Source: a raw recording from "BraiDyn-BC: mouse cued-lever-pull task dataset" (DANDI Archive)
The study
Water-restricted, head-fixed mice learned over 15 sessions to pull a lever with the right forelimb within 1 s of a tone and hold it for a water drop, while calcium activity was imaged across the dorsal cortex.

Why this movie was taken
It is one of many recordings (25 mice) collected to relate cortex-wide activity to movement and learning; the excerpt was not chosen for what it shows. Awake female VGluT1-Cre::Ai162 mouse, 214 days old, training day 11. GCaMP6s in excitatory neurons reports population calcium, not single cells, through the intact skull. Left panel: blue-excited fluorescence, fixed contrast. Right panel: blue minus violet dF/F, which reduces blood-flow signals (some remain on vessels), against each pixel's 25th percentile in the clip; black -7.0%, white +38.3%, brighter = more active. Olfactory bulbs top, visual cortex bottom, left hemisphere left. 199 frames, 0-59.4 s, about 0.3 s each (9 raw frames averaged), so faster events blur. No scale. Tones (0.2 s) without a timely pull: 3.9, 8.3, 13.8, 20.6, 25.2, 29.8, 34.4, 42.0, 50.9 s; tone with successful pull: 55.9 s; water: 56.9 s. Lever pulls: 9.8, 16.5-16.9, 37.5-38.0, 45.0-45.8, 46.9, 56.8-58.5 s. Licks: 16.6-16.9, 37.5-37.8, 44.8-45.8, 56.9-58.5 s.

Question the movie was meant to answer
Does activity across the dorsal cortex change around tones, lever pulls, licking, water or body movement, and if so where and when?

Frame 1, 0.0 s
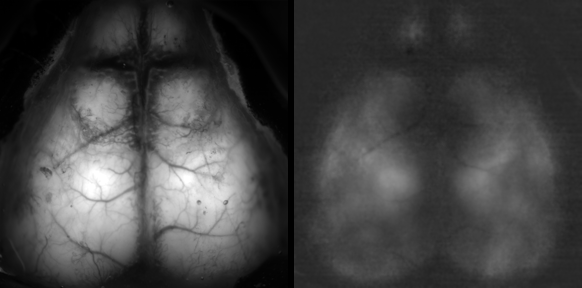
The system is the dorsal cortex of an awake, thirsty mouse, with the olfactory bulbs in front, motor areas behind them, somatosensory cortex toward the middle and sides, and visual cortex at the back. When excitatory neurons fire, calcium enters them and GCaMP6s brightens. Each point pools many cell bodies and their processes, and the sensor decays over hundreds of milliseconds or more, so the signal is a smoothed map of regional activity. In other work, the sensory, motor and association areas, linked through the thalamus and callosum, are often co-active across hemispheres, and movement drives much of the cortex. Here the tone, the right forelimb pull, licking and water can each be compared with that map; left forelimb motor and somatosensory cortex should serve the pulling limb.

No task event has been logged yet, but the cortex is not silent. Paired medial patches, probably hindlimb and trunk somatosensory cortex, stand roughly 12-17% above their low reference, with weaker activity (about 5-9%) in frontolateral, lateral somatosensory and posterior cortex, while medial frontal cortex stays near reference. The load sensor averages 1.3 times the session mean over the first 2 s, so a posture shift or other body movement fits hindlimb and trunk activity, although that average cannot time it. The patches' brightness in raw fluorescence partly reflects resting expression and optics, which dF/F discounts.

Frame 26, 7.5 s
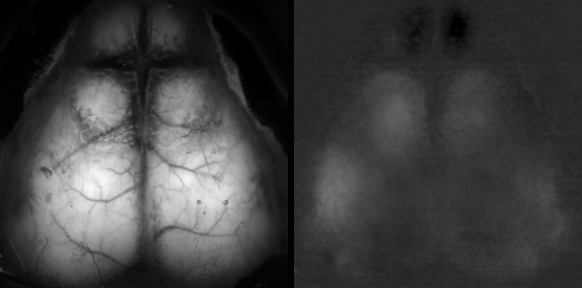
The cortex moves through several activity patterns without a logged pull or lick. The load sensor falls from 1.3 to 0.5 times its session mean over these seconds, so large body movements do not explain the later patterns; internal state or unlogged whisker and face movement may. By 1.2 s both olfactory bulbs rise strongly, to about 25-30%, while posterior cortex and the medial somatosensory patches stay active and frontolateral cortex dips slightly. The bulb signal probably comes from VGluT1-expressing mitral and tufted cells; in other work their pooled activity follows sniffing (PMC3610170), though breathing was not logged. It then waxes and wanes, reaching reference or below by 4.2 s, returning at 5.4-5.7 s and falling to the bottom of the scale by 7.2 s, when reduced firing or residual blood signal could contribute.

Activity has already shifted to frontolateral cortex by 3.6 s, before the 3.9 s tone, and it fades by 4.2 s, so no sustained cortex-wide rise follows the tone. The strongest frontal event comes later: frontal motor and frontolateral cortex rise from 6.3 s to about 11-15% on both sides at 6.9 s, three seconds after the tone and without a pull. By 7.5 s a weaker frontal remnant is left-biased and paired with left lateral somatosensory cortex. This pairing, probably including whisker cortex, suggests right-sided whisker or face movement; it precedes the next tone and pull.

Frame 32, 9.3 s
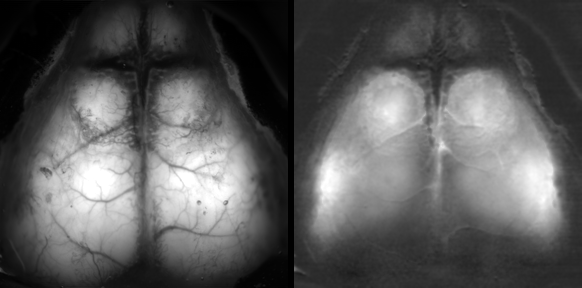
The cortex enters a strong, bilateral sensorimotor activation after the 8.3 s tone and before the 9.8 s pull. The earlier left-biased activity first fades to near reference by 8.4 s. Frontal motor and lateral somatosensory cortex then rise faintly at 8.7 s and steeply through 9.0 and 9.3 s, when lateral cortex nears the top of the scale. Medial somatosensory cortex joins more weakly, while posterior visual cortex stays low, so this is not a uniform cortical rise.

The spread across both hemispheres, rather than left forelimb cortex alone, suggests whisker, face or body movement, perhaps with preparation for the late pull. The load sensor averages 1.7 times its session mean over 8-10 s, so the body did move around this time. The tone may have triggered it, but one trial cannot exclude spontaneous movement. No licks are logged here. Faint edges along the skull margin at 9.3 s hint at slight motion.

The midline sinus and its draining veins brighten from 8.4 s, before the surrounding tissue and before the brain shifts. The violet-excited signal rises there too, by about 7% at 8.7 s, so the vein is probably holding less blood rather than reporting neuronal calcium. In other work, blood in the large draining veins falls early when a mouse starts to move (PMC11931294).

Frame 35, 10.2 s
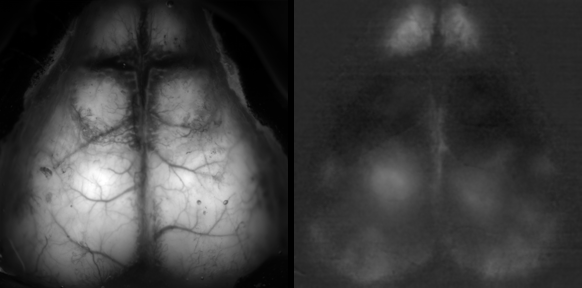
The sensorimotor burst ends almost as quickly as it began, and the lever pull at 9.8 s falls on its decline. Frontal motor and lateral somatosensory cortex lose about half of their signal by 9.6 s and keep only about 5-7% by 9.9 s. By 10.2 s frontal cortex is slightly below reference, which could reflect reduced firing or uncorrected blood signal. Given GCaMP6s's slow decay, most of the extra firing probably stopped around 9.3 s, so the burst fits movement before the pull, or its preparation, better than sensory feedback from it.

Medial somatosensory cortex outlasts the burst, more strongly on the left. Feedback from the right limb could contribute, but these patches were also active without a pull at 0 s, and they fit hindlimb and trunk feedback from the body movement recorded over these seconds. Meanwhile the olfactory bulbs climb from 9.6 s and posterior cortex rises weakly. This combination with a frontolateral dip resembles 1.2 s, suggesting a recurring internal state, perhaps with sniffing, rather than a pull-specific response. The vein signal fades more slowly than cortex, as expected for blood.

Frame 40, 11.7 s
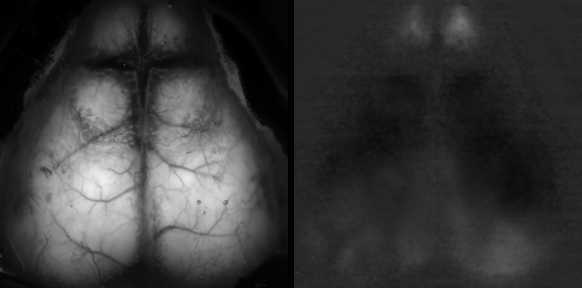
Sensorimotor cortex goes from its burst into a trough without any logged tone, pull or lick. Frontal motor and lateral somatosensory cortex, the areas that had fired most, sink further below reference from 10.5 s. They are lowest at 11.4 s, especially in right lateral cortex, then partly recover by 11.7 s. Reduced excitatory firing during a quiet period is the likeliest explanation. The load sensor averages 0.7 of its session mean over 10-12 s, so the body had quietened. Blood absorption seems a small part: the violet-excited signal falls about 3% just after the burst but is within about 1% of its reference when the trough is deepest, and the partial recovery takes only about 0.3 s.

The medial somatosensory patches fade through 11.1 s, the left last, so their activity after the pull was brief. The left olfactory bulb declines, while the right holds and briefly rises to about 12% at 11.4 s, and weak posterior activity becomes right-biased by 11.7 s, showing that the regions and the two bulbs are not sharing one signal.

The midline vein signal, which had outlasted the cortical burst, reaches reference by 10.5 s.

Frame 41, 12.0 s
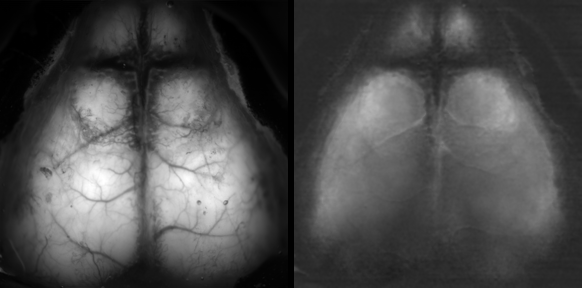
Frontal motor and lateral somatosensory cortex fire together in a second bilateral burst, this time with no logged tone, pull or lick. Within one 0.3 s frame, these areas go from their trough to roughly 13-21% above reference, strongest in frontal and lateral frontal cortex and running back along both lateral margins. A population calcium rise can be this fast, whereas a blood-volume change should be slower.

The pattern resembles the burst at 9.0-9.3 s, so neither a tone nor a lever pull is needed to produce it. The load sensor reads 0.7 before and about 1.0 after this moment, no more than its session mean, so a large body movement is unlikely; unlogged whisker or face movement or a spontaneous state change fits better. Faint edges along the vessels and skull margin suggest that the brain shifted slightly, but cannot explain the broad rise. This weakens my suggestion that the 8.3 s tone triggered the first burst.

Medial somatosensory cortex rises only weakly, and the right posterior activity fades. The olfactory bulbs stay active, the right more strongly.

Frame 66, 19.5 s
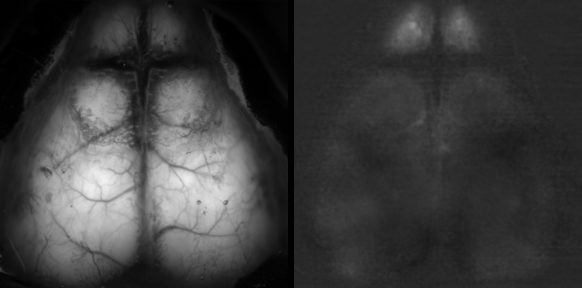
The cortex peaks in its second burst at 12.3 s, falls into a deep trough, then fires twice around an unrewarded pull with licking. By 13.2 s frontal motor and frontolateral cortex reach the bottom of the scale, deeper than after the first burst. The violet-excited signal changes by only about 1% there, so reduced firing explains most of this dip. At 14.4 s, after the 13.8 s tone, they have only partly recovered.

Frontal and frontolateral cortex rise again at 15.0 s, just after the 1 s response window, and peak at about 15-18% at 15.3 s, well before the 16.5 s pull; visual cortex then dips. As the lever moves at 16.5 s a second, broader rise adds far-lateral somatosensory cortex at about 20%. By 17.1 s, just after pull and licks, medial somatosensory and posterior visual cortex are also active on both sides as frontal cortex declines. That fits sensory feedback from face, limbs and body, rather than right forelimb feedback alone; the load sensor averages twice its session mean over 16-18 s. At 18.3 s frontal cortex is at reference while posterior cortex and the olfactory bulbs are strong, repeating the 1.2 s pattern. By 19.5 s the cortex is near reference, with only the bulbs clearly active.

The midline vein signal lasts from 13.5 s through the pull and reverses by 18.3 s, even with frontal cortex in its trough, so it is probably blood.

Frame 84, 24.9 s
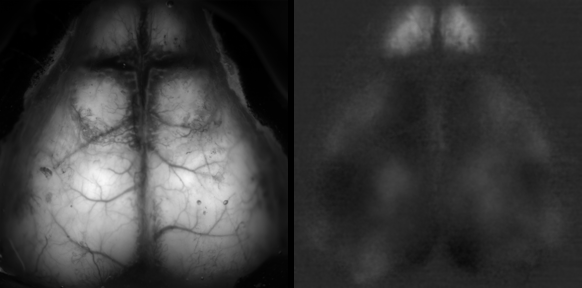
The cortex cycles through several bilateral states with no pull or lick, so a missed tone does not mean a silent cortex. Lateral and medial somatosensory areas sink below reference by 20.4 s, before the 20.6 s tone. At 21.0 s, about 0.4 s after the tone, frontal and far-lateral cortex rise briefly to about 5-9% on both sides, which could be a weak tone response or spontaneous. By 21.3 s only the far-lateral margins and a left posterior, probably visual, patch remain clearly active.

At 21.9 s probable retrosplenial cortex jumps from about 3% to 15% on both sides of the midline, together with the sinus, and by 22.2 s activity is modest but broad, spanning frontal, somatosensory and retrosplenial cortex, while lateral visual cortex stays low. That is over a second after the tone, late for a direct auditory response. The load sensor averages 2.2 times its session mean over 22-24 s, so body movement or the arousal with it fits better. Frontolateral cortex is slightly below reference by 23.1 s, then the paired medial somatosensory patches rise to about 10-12% at 23.7-24.0 s, as hindlimb and trunk feedback would, and the olfactory bulbs brighten. By 24.9 s the patches fade, the bulbs stay strong and frontolateral cortex recovers weakly, before the next tone.

The midline veins stay bright at 23.1 s despite the frontolateral dip, and the violet-excited signal rises there too, so they probably hold less blood, as draining veins do at movement onset in other work (PMC11931294).

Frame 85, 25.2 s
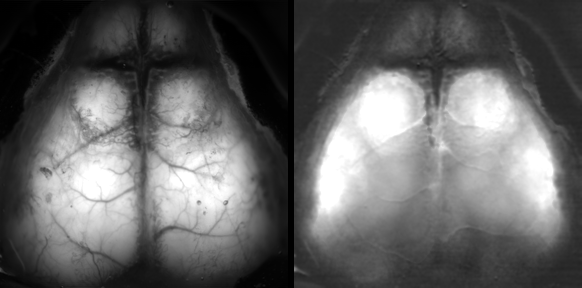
Frontal motor and lateral somatosensory cortex fire together in the strongest bilateral burst so far, in the frame that coincides with the 25.2 s tone. Within 0.3 s they go from barely above reference to the top of the scale, with the left frontal area saturating most widely. Medial somatosensory cortex rises moderately and posterior visual cortex much less, so the sensorimotor areas dominate a broad activation.

Such speed fits synchronous firing rather than blood volume. The tone may have triggered a startle or orienting response, but similar bursts occurred without tones, and 0.3 s averaging cannot show whether this rise preceded the sound. The load sensor averages only 0.8 of its session mean over 24-26 s, so a sustained body movement is unlikely, although a brief startle could be diluted in that average. No pull or lick accompanies it, so sensorimotor activation this strong did not ensure a lever pull.

The olfactory bulbs drop sharply at the same time, perhaps too fast for GCaMP6s decay alone. Bright edges along vessels and the skull margin indicate brain movement, the largest shift so far though well under a pixel, which may exaggerate that drop and the midline vein signal.

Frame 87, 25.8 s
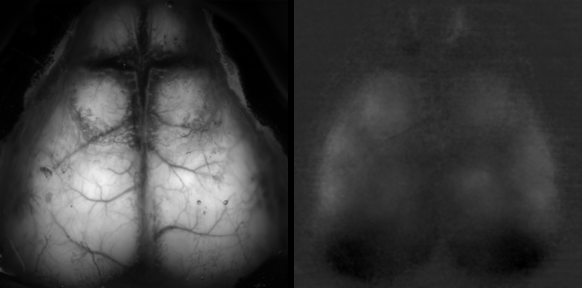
The sensorimotor burst ends as fast as it began, with no pull or lick, so the tone at 25.2 s is missed despite strong cortical activation. Frontal motor and lateral somatosensory cortex fall by a third to a half at 25.5 s and to roughly 4-7% by 25.8 s, leaving a faint remnant on both sides. This is faster than GCaMP6s decay alone would usually allow, so rising blood absorption or the end of brain movement probably speeds the apparent drop; the violet-excited signal falls over the same frames, so not all of the brightness was calcium. The right medial somatosensory patch outlasts the left.

Posterior visual cortex dips on both sides, from near reference at 25.5 s to about 5% below it at 25.8 s. Unlike earlier troughs, this dip falls where the burst was weakest, so local blood flow following firing does not easily explain it. Reduced visual firing is possible, as is residual blood signal.

The vessel edges have faded and the midline veins no longer stand out, so movement probably did add to their signal at 25.2 s. The olfactory bulbs still fall to near reference, suggesting a real decline.

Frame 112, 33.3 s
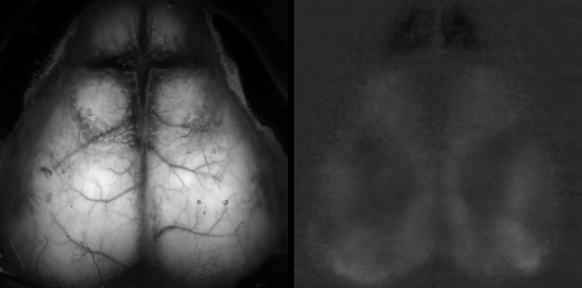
The cortex passes through many regional states while the mouse is almost still: no pull or lick is logged, and the load sensor reads only 0.1-0.4 of its session mean from 26 s on. Sensorimotor cortex falls into a trough at 26.4 s and rebounds within one frame at 26.7 s, and by 27.0 s frontal motor and far-lateral somatosensory cortex remain active on both sides while medial somatosensory cortex dips. By 27.9 s this has reversed: frontolateral cortex is low, and posterior, probably visual, cortex peaks at about 15-23%, more strongly on the right. Frontolateral cortex is strongly active again at 29.4 s, with a left posterior patch remaining. That precedes the 29.8 s tone, so the sound cannot have caused it, and the 25.2 s coincidence may also be chance.

At 30.9 s, about a second after the tone, activity is weaker and more medial, running from frontal cortex back through probable retrosplenial cortex. The midline sinus stays darker between these strips, favouring neuronal calcium over blood signal. A similar but stronger frontal and retrosplenial state returns at 32.4 s, more than two seconds after the tone, so spontaneous activity fits better than a tone response.

By 33.3 s most cortex has quietened, leaving weak posterior activity. The olfactory bulbs, weakly active at 28.8-30.0 s, are below reference from 31.5 s, perhaps because sniffing eased. With so little body movement, these changes probably reflect internal state or small face and whisker movements.

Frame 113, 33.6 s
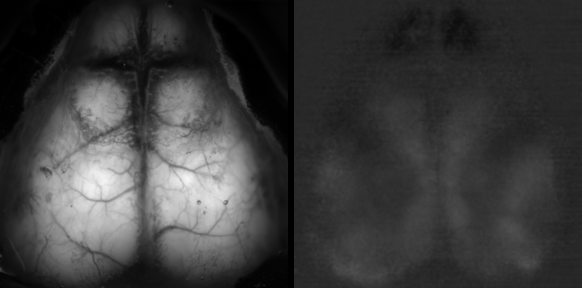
The cortex stays in a quiet state between tones, 0.8 s before the 34.4 s tone and with no logged pull or lick. The weak activity left is only a few percent above reference, and it shifts slightly. The right posterior, probably visual, patch fades a little, while paired strips beside the midline, from medial frontal cortex back through probable retrosplenial cortex, become slightly clearer. Far-lateral somatosensory cortex stays weakly active on both sides, and frontolateral cortex slips to about reference or just below.

These changes are small enough to be ordinary fluctuation, so one frame does not establish a new event. The medial strips do recall the pattern at 30.9 s, and the sinus between them again stays darker, which favours weak neuronal activity over blood signal. The olfactory bulbs remain below reference, the right more clearly, so their low state has lasted since 32.1 s. No sensorimotor burst is building yet.

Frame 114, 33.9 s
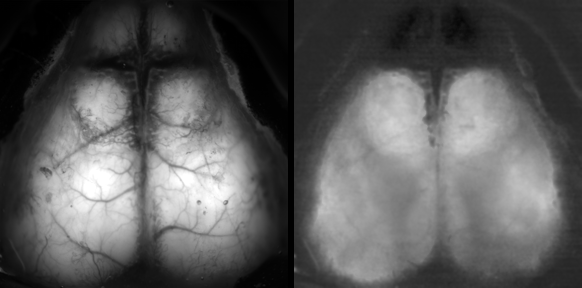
The whole dorsal cortex fires at once, the most widespread activation so far, about half a second before the 34.4 s tone and with no logged pull or lick. Within one 0.3 s frame, excitatory populations go from near reference to about 25% in frontal motor cortex, nearly as high in right lateral somatosensory cortex, and roughly 20% along the posterolateral margins. Earlier bursts largely spared visual areas; here visual and probable retrosplenial cortex join on both sides. Medial somatosensory cortex takes part at about 17%, and right visual cortex rises least, to about 12%.

The load sensor averages 0.1 of its session mean over 32-34 s, and the brain hardly shifts, so a body movement is an unlikely cause. A sudden spontaneous switch of state, carried by the thalamus and neuromodulators, fits better; whisker or face movement cannot be excluded. The tone cannot have triggered it, although anticipation is possible. Blood volume should change more slowly, and the olfactory bulbs stay below reference, arguing against a general illumination change.

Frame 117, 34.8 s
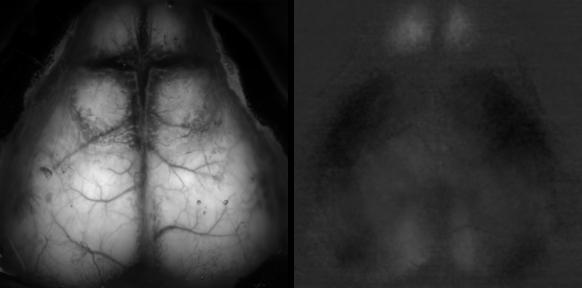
The cortex-wide burst holds for about 0.6 s and then collapses, and the 34.4 s tone falls within that collapse without producing a visible new rise or a pull. Firing is still widespread at 34.2 s, slightly weaker in frontal and retrosplenial cortex and clearly weaker in right visual cortex, while right lateral somatosensory cortex and the left posterior margin persist. By 34.5 s most areas are below about 10%. So steep a fall needs firing to stop almost everywhere at once; the violet-excited signal changes by only about 2-5%, so blood explains little of it.

By 34.8 s frontolateral cortex has sunk to about 4% below reference, more broadly on the right, with smaller posterolateral dips, while paired medial posterior patches stay weakly active. Even a near-global burst thus ends in the same frontolateral trough as before.

The olfactory bulbs rise as cortex falls, from below reference to roughly 6-8%. Their recovery starts by 34.2 s, probably before the tone, so renewed sniffing as part of a state change fits better than a response to sound.

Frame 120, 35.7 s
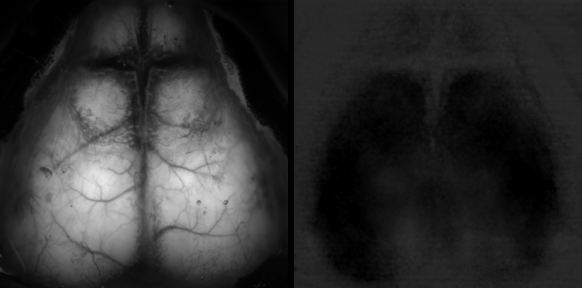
The dorsal cortex sinks into its most extensive trough so far, and the 34.4 s tone passes its 1 s response window without a pull. The deficit spreads from frontolateral cortex through frontal motor cortex at 35.1 s. By 35.4 s, frontal and lateral areas and much of medial somatosensory cortex are at the bottom of the scale on both sides, so their true depth is hidden. Medial posterior, probably retrosplenial, cortex is relatively spared.

Widespread withdrawal of excitatory firing is likely. Absorption by blood does increase after the 33.9 s burst: the violet-excited signal falls by about 4-5% in frontal and lateral cortex at 35.1 s. The subtraction should remove most of this, and the remaining dip is at least 7%. Medial somatosensory cortex fired less than frontal cortex in the burst and still sinks as strongly, so blood following local firing is not a full explanation. Partial recovery by 35.7 s, clearest in medial somatosensory cortex on both sides, is also fast for blood alone.

The olfactory bulbs peak at about 10% at 35.1 s and fall to about reference or just below by 35.7 s, so their rise was brief and ended while cortex was still low.

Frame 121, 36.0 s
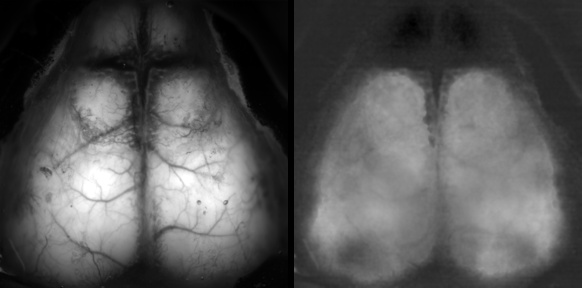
The whole dorsal cortex rebounds from its deepest trough into a synchronous bilateral burst, with no logged pull or lick. Within 0.3 s, excitatory populations across frontal, motor and somatosensory areas go from below reference to roughly 12-19%, and posterolateral cortex to about 22%. Medial somatosensory cortex reaches about 17%, the same as at 33.9 s, while frontal and lateral somatosensory cortex are weaker than then, so this activation is more even. Lateral visual patches lag, the left most clearly, and midline retrosplenial cortex is weaker.

So fast a reversal suggests that the trough was largely withdrawn firing rather than blood. The rise comes 1.6 s after the missed tone and 1.5 s before the next pull, so a direct response to either is unlikely. The load sensor averages 0.6 of its session mean over 34-36 s and the brain does not shift, so body movement is an unlikely driver. A slow global alternation between synchronous firing and quiet fits better, as can occur in a still, drowsy animal, though drowsiness was not measured.

The olfactory bulbs fall to about 5% below reference and the anterior sinus stays dark, arguing against an illumination change.

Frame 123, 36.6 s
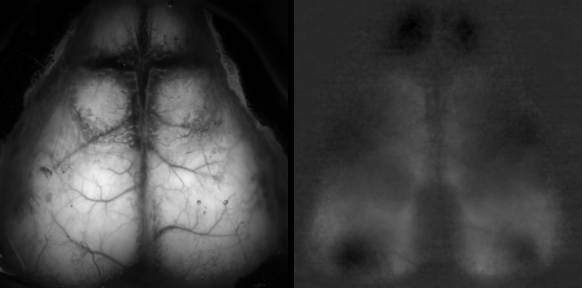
The cortex-wide burst holds for roughly 0.6 s and then collapses, 0.9 s before the next pull, so it ends without a logged pull or lick. At 36.3 s excitatory populations are still widely active, but lateral frontal areas are already weakening while posterolateral cortex, the right visual patch and the medial somatosensory patches persist. By 36.6 s frontolateral cortex is at or slightly below reference, and posterior cortex keeps only about 5-9%. As at 34.5 s, the fall is steep, and the violet-excited signal changes by only a few percent, so an abrupt stop in firing explains more of it than blood does.

The collapse exposes regional borders. Retrosplenial cortex is near reference on both sides of the midline, sharply set off from more active neighbours and wider than the sinus, so this is not just a vessel. Lateral visual patches, probably primary visual cortex, dip relative to their neighbours, below reference only on the left, while surrounding cortex stays active. Visual areas are therefore not acting as one unit.

The olfactory bulbs ease toward reference at 36.3 s but are low again by 36.6 s.

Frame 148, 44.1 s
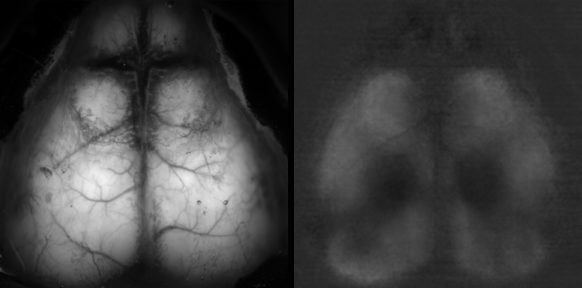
The mouse pulls and licks without reward, and its sensorimotor cortex is broadly active during the act. Frontal and frontolateral cortex jump to about 12-17% in the frame of the 37.5 s pull, with no lead resolved here. At 37.8 s frontal motor, far-lateral and medial somatosensory cortex fire on both sides, and the medial patches peak at 38.1 s. The right medial patch is briefly brighter than the left, so feedback from the right forelimb alone cannot explain it; trunk or hindlimb movement probably contributes, and the load sensor rises to 1.6 times its session mean over 38-40 s.

By 39.0 s frontal cortex is slightly below reference while weak medial activity remains. By 40.2 s most cortex is low, posterior areas deepest, yet the olfactory bulbs remain strongly active, so the low state is not global.

Another bilateral burst begins at 41.4 s, before the 42.0 s tone, in frontal and frontolateral cortex at about 20%, while the bulbs are below reference. It then shifts to far-lateral somatosensory cortex, strongest on the right by 42.0 s. The load sensor reads only 0.1-0.2 over 40-44 s, so this burst needs no body movement. It has mostly gone by 42.9 s, without a pull. At 43.5-43.8 s retrosplenial and then visual cortex rise to about 10%. At 44.1 s frontolateral cortex is moderately active, but medial somatosensory cortex dips, opposite to its state during the pull. The next pull is 0.9 s away, so preparation is possible but unproven.

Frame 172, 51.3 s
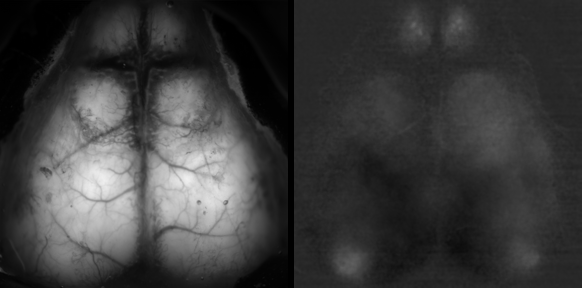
Excitatory activity around the pull and licks at 44.8-45.8 s spans both hemispheres' sensorimotor cortex, then shifts backward. Frontal and far-lateral cortex rise at 44.4 s, about 0.6 s before the lever moves, and peak at 44.7 s. Medial somatosensory cortex reverses its dip more slowly, reaching about 15-22% at 45.3-45.6 s. This order fits movement onset followed by hindlimb and trunk feedback, and the load sensor averages 2.8 times its session mean over 44-46 s. The midline sinus flashes at 44.7 s, in the violet-excited signal too, as expected if its blood volume falls at movement onset.

At 46.5 s frontal cortex is near reference while the olfactory bulbs are strong. By 47.7 s, after the 46.9 s pull, the medial patches and posterior visual margins dominate and frontal cortex stays weak. Nearly all cortex is active at 48.6-48.9 s without a pull or lick, strongest posterolaterally; body load is still 1.2 times average, so continued movement or arousal is likelier than forelimb feedback.

Most cortex is quiet by 50.1 s, with paired focal dips in lateral somatosensory, perhaps whisker, cortex. At 51.3 s, 0.4 s after the missed tone, frontal activity is only a few percent and broader on the right, with small bilateral posterior visual patches. A weak tone response is possible, but right-sided dominance does not suggest specific right forelimb preparation.

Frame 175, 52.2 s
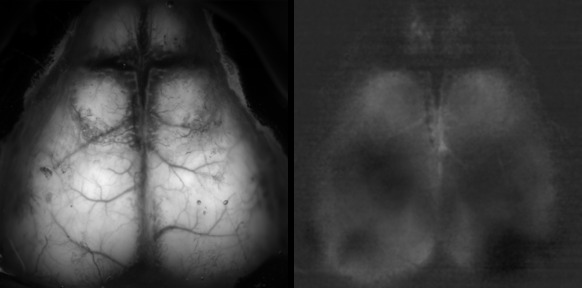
The cortex fires in another widespread bilateral burst after the 50.9 s tone, then collapses as the 1 s response window closes without a pull or lick. By 51.6 s frontal motor cortex reaches roughly 30% above reference on both sides, with lateral somatosensory and left posterior cortex lower. A delayed tone-evoked orienting response or arousal is possible, but similar bursts occurred without tones. The load sensor reads only 0.5-0.6 of its session mean over 50-54 s, so little body movement accompanies it, despite faint edges at the skull margin.

Medial somatosensory cortex stays only a few percent above reference, unlike its strong activity during the lick-accompanied pulls, so hindlimb and trunk areas were probably little engaged. Firing weakens slightly by 51.9 s, and by 52.2 s frontal cortex keeps only about 7-8%. Right visual cortex sinks below reference, and the left visual patch active at 51.3 s is now a focal dip.

The bulbs stay weak throughout, at about 2-6%. The midline vein signal outlasts the burst, and the violet-excited signal is raised there too, consistent with residual blood signal.

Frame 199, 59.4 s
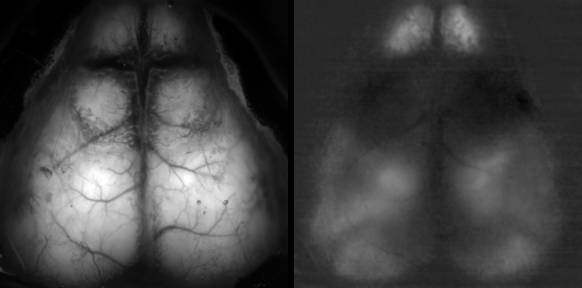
The mouse makes its only rewarded pull with sensorimotor cortex already active before the tone. The cortex first sinks into a trough at 52.8 s; far-lateral somatosensory cortex, more on the left, is active by 53.7 s, and frontal motor cortex rises on both sides at 54.6 s. Frontal cortex then stays near 15-22% for over two seconds, while the olfactory bulbs sit at the bottom of the scale. By 55.8 s lateral somatosensory cortex has joined, around the 55.9 s tone. Since the rise began over a second earlier, the tone did not start it. The load sensor averages only 0.2 of its session mean over 54-56 s, so the body was still; alertness, anticipation or facial movement fits better than body movement and may have favoured the timely pull.

At 57.0 s, during the pull, water and first licks, far-lateral somatosensory cortex is strong on both sides, fitting face and mouth feedback. Frontal cortex falls to about 4-6% by 58.2 s although pulling and licking continue, so its signal does not simply track movement. Medial somatosensory cortex climbs from 57.0 s and, with posterior visual cortex, stays active to 59.4 s as body load reaches 2.7 times average, while frontal cortex drops to reference or just below and the bulbs become strong. This backward shift also followed unrewarded pulls, so reward is not required.

